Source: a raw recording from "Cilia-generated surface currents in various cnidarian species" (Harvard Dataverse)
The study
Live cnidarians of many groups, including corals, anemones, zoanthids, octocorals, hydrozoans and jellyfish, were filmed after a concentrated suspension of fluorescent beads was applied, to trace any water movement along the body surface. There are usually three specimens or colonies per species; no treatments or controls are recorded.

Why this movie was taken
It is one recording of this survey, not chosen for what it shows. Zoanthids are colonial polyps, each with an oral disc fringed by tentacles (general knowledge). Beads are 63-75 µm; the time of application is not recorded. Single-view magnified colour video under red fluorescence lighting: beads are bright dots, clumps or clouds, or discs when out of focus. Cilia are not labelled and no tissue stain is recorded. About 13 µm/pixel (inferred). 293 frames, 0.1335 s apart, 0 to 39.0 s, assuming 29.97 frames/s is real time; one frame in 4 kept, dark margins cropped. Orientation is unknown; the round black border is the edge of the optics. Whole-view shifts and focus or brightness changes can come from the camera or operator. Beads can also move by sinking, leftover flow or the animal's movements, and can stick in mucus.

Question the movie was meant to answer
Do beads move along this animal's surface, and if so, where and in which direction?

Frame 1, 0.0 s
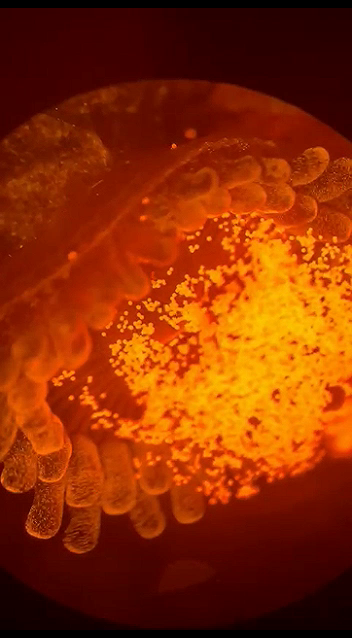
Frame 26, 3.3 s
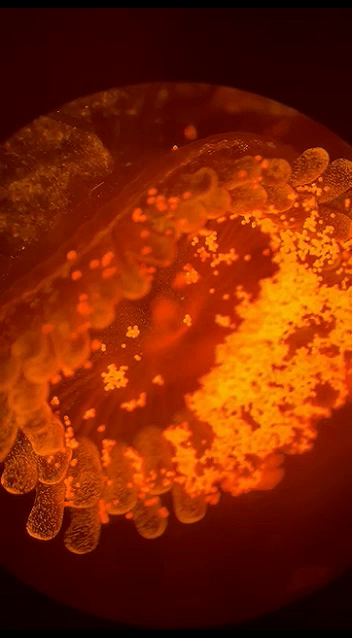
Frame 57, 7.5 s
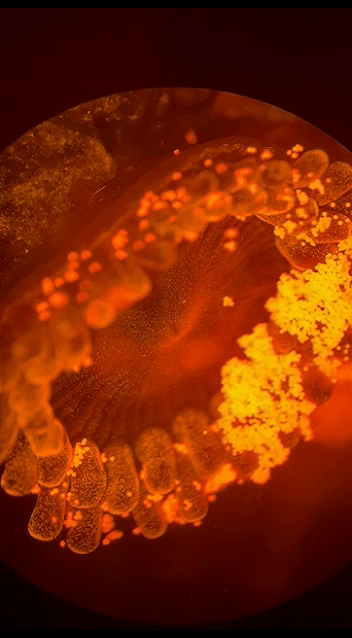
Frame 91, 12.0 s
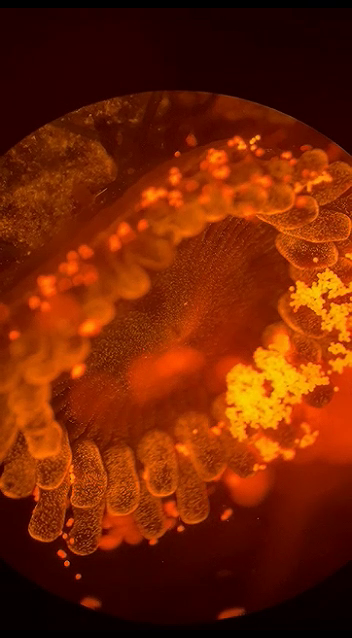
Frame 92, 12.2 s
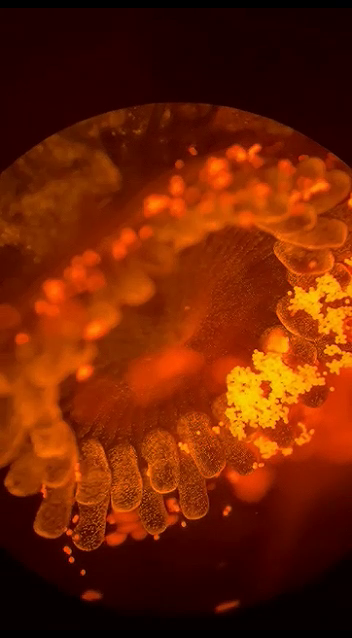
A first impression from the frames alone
The disc sheds a dense bead load toward opposite rims while the tentacles stay almost still. Within about 7 s the disc is almost bare, with the sheet retreating toward one rim and beads travelling to the other. A single tilt or uniform current cannot send beads both ways, so outward ciliary transport is the best candidate. Residual application flow and a domed disc remain possible because the application time and disc shape are unknown. It directly addresses the survey question.

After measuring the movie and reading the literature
Zoanthid oral disc sheds beads outward
Beads dropped on the face of a zoanthid polyp stream away from its centre in every direction and clear most of it in under ten seconds, as the authors already report for this species, although this movie alone cannot prove that cilia do it.

The decisive tests (arrested cilia, a passive cast, disc height) cannot be run on these movies, so what follows establishes the motion, not its cause.

A zoanthid polyp covered with a dense layer of 63-75 um beads sheds it outward. In specimen 1 the share of the oral disc under bright beads falls from 36% to about 3% in 8 s. The first reader saw beads going to opposite rims; tracking shows an early radial outflow. In the first 3 s, 208 tracks give a divergence of +0.22 per second against a shuffled range of +/-0.04, and 8 of 8 sectors move outward at about 130-210 um/s. Both strain axes stay positive in 6 of 6 analysis settings, though the size of the divergence varies from 0.17 to 0.64. The substrate is fixed in those frames and trackable tentacles move under 2 px. Neither an oblique view nor the frame thinning can produce opposite directions.

The direction repeats in 3 of 3 specimens. Among moving bright beads, 244 of 245 go outward in specimen 3, and 368 of 381 and 69 of 73 in two movies of specimen 2. It also fades: specimen 3 is no longer outward at 27-32 s (35 out, 29 in), and specimen 2 drops to a median near 1 um/s by 20-26 s in one take.

A tilt or uniform current cannot explain the early outflow. Leftover flow, including a jet striking the disc, and sliding down a dome remain possible. Sliding looks too slow on a gentle slope, since free vertical fall of one bead is about 160 um/s by my estimate from the paper's bead density. Late arrivals in specimen 1 are mixed evidence. Seven clumps cross the disc at 13-28 s at 192-244 um/s; 4 of 7 swing from up-left to the right and speed up, which a straight current does not explain. But as a group they show no significant divergence, none leaves toward the lower right, and a one-sided drift is plain. So they do not by themselves exclude external water movement. Ciliary transport remains the best explanation, at about 75%, helped by the authors' statement that the water had settled before filming.

The finding is already in print. The nearest paper I opened, the source paper PMC13111671, places Zoanthus sociatus among animals with 'currents predominantly directed away from the polyp mouth' and describes 'stellar' currents on zoanthid discs. What is left is a set of numbers. An inward return path above the disc is possible but rests on one movie. The observation is sound; the mechanism is plausible, published and untested here.

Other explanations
1. Leftover or later external water flow as main cause (about 14%). For: application time is unrecorded; outward speed fades in all specimens; a one-sided drift is present late in specimen 1. Against: a source centred on the disc early and outward flow in 3 of 3 specimens; turning late clumps (4 of 7); authors waited for the water to settle. A downward pipette jet striking the disc would also spread outward, and this movie cannot exclude it for the first seconds.

2. Beads sinking down a domed disc (about 10%; may contribute). For: beads are denser than seawater (1.090 g/cm3); disc slope unmeasured; fading would fit beads reaching a flat rim. Against: my Stokes estimate for a 69 um bead is about 160 um/s in free vertical fall, so a shallow slope should give much less than the measured speed (inference; clumps and dense sheets can fall faster).

3. Uniform current or tilt: excluded as the sole cause of the early outflow, because both strain axes are positive in 6 of 6 settings and 8 of 8 sectors are outward.

4. Muscle or tentacle sweeping (about 1%): visible tentacles move under 2 px in frames 1-23.

5. Camera shift, zoom, focus or projection: excluded. Substrate is fixed to 0.1 px in frames 1-23. An oblique view rescales speeds and adds one common direction for sinking beads, but cannot make opposite directions.

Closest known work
PMC13111671 (opened; source paper, nearest known): same species, same deposit, same direction (away from the mouth), same ciliary reading. Left as new: only a clearance time, a divergence value and track counts, absent from the passages I read. 

PMC13319206 (opened): black corals, ciliary flow up to the mouth then laterally toward the tentacles, with vortices; another hexacoral order, and that work includes ciliary inhibition. 

PMC7200650 (abstract only): ciliary vortices in Porites lutea tested with arrested cilia; different animal, no disc clearance in the abstract. 

PMC12377810 (abstract only): pulsating corals, flow by tentacle pulsation; different mechanism.

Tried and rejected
My earlier argument that late clumps going 'in then out' prove a persistent source was tested and failed as a stand-alone proof: 7 clumps, divergence CI includes zero, none leaves toward the lower right; crossing the disc in one direction also gives in-then-out. Late radial-speed windows with a green threshold of 90-120 are dominated by static tissue spots and were replaced by bright-bead counts. One 'clump' in a check (f217-293, 40 um/s, at the crown) is probably tentacle or stuck beads and was not counted. Phase correlation on the blurred upper-left tentacles and one lower-left value (19 px) are misregistrations. Bottom-crown red signal fell (26% to about 15%) as the sheet left it, so it does not show delivery there. Uniform current and camera motion were rejected for the early outflow. Searches for older zoanthid or anemone ciliary-current papers found nothing relevant.

